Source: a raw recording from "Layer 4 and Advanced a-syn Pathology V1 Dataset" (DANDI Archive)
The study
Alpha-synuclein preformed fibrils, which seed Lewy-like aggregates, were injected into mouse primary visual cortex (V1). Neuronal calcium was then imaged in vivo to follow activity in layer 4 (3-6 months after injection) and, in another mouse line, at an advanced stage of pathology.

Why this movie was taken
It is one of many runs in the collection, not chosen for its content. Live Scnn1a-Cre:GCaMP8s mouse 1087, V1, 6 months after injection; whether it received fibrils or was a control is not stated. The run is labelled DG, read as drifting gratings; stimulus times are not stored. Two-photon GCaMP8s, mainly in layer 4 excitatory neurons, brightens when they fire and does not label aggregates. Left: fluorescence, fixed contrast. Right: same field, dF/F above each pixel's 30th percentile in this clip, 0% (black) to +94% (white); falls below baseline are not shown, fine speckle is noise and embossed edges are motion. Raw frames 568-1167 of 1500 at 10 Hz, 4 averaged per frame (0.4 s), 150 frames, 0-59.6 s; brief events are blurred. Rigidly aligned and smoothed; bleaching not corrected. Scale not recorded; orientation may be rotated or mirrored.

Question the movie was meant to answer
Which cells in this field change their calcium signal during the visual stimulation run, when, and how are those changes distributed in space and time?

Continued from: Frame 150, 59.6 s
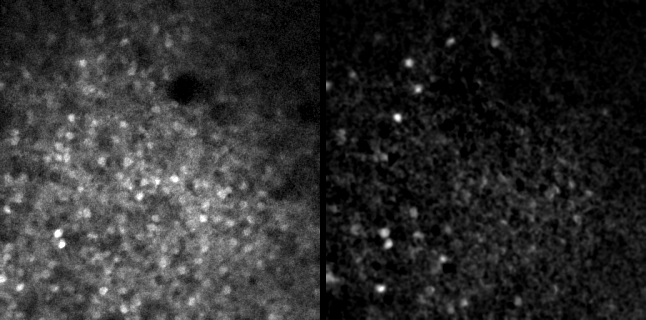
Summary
Excitatory neurons, mainly in V1 layer 4, report firing here as calcium entry that brightens GCaMP8s. Typically about ten of some 180 detectably responsive somata were clearly raised at once, from one at 48.8 s to about 25 at 30.4 s, and membership kept changing. The first set had largely been replaced by 6.4 s. One edge cell stayed raised from about 10 to 25 s. Activity then moved through a distant pair (from 24.4 s, both still active at 27.6 s), cells around the vessel (28-31 s), low-field cells (30-35 s) and separated cells (37-43 s). After near-silence at 48.4-48.8 s, low-field neurons were recruited in sequence (49-52 s), followed by cells near the vessel and then on the side away from it until 59.6 s. Some cells returned: the central cell of 0.0 s fired again at 32.0 s, and the low-field leader fired at 42.4, 49.6 and 58.0 s. Plateaus of several seconds outlast GCaMP8s decay, so they probably reflect repeated spiking. Diffuse calcium rose and fell repeatedly, for example dropping at 15.2-16.0 s and returning at 28.0 s. Shared activity in dendrites and axons could cause this; measured tissue shifts did not track its size, although movement contributed in some frames.

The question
The movie answers this partly. It shows which somata changed and when: compare the sets at 0.0, 16.0, 28.0 and 59.6 s with the lull at 48.8 s. Changes were sparse, sequential and distributed across the field, sometimes loosely clustered (14.8 s), with no travelling front. Responses that persisted as haze fell (16.0, 27.6, 33.2, 51.2 s) are most secure; those seen only with haze or embossing (11.6, 21.6, 30.4 s) are not. Four-frame averaging blurs exact onsets, and decreases are hidden. A spontaneous-activity run from another mouse turned over at a similar pace, so this pattern alone does not indicate grating responses. Without stimulus times or treatment, the movie cannot assign visual responses, tuning or a synuclein effect.

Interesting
1. Close neighbours often diverged: vessel-side cells at 29.2 and 51.2 s, the close pair at 29.2 s and the low-field pair at 53.2 s. They could receive different inputs or prefer different gratings. I am fairly confident of separate activity, not of its cause. Neuropil-corrected traces aligned to stimulus times would test tuning, and would show whether returning cells follow repeats of one grating.

2. The edge cell's roughly 15 s elevation is among the longest, but it is not unique: two cells nearer the same corner were raised for 11 s or more, and the spontaneous run held one episode of about 19 s. Persistent local drive is possible; slow depth drift could add to it. In another fibril model, layer 2/3 neurons of somatosensory cortex were more active (PMC8643497), but nothing here shows these cells are abnormal. Full-run traces, spike inference, comparison of fibril and control mice, and later phospho-synuclein staining of the same cells could tell.

3. Haze and somatic firing can separate: haze rose at 55.6 s with few strong somata, while somata stayed raised as it fell at 16.0 and 27.6 s. In other V1 work neuropil activity is coherent over at least 200 µm and depends on brain state (PMC5519560), so shared input to dendrites and axons is plausible. Here it changed almost independently from one 0.4 s frame to the next, more abruptly than in three other runs, so my confidence in a purely neural cause is moderate at best. Running and pupil records, with a calcium-insensitive reference label, would separate these.

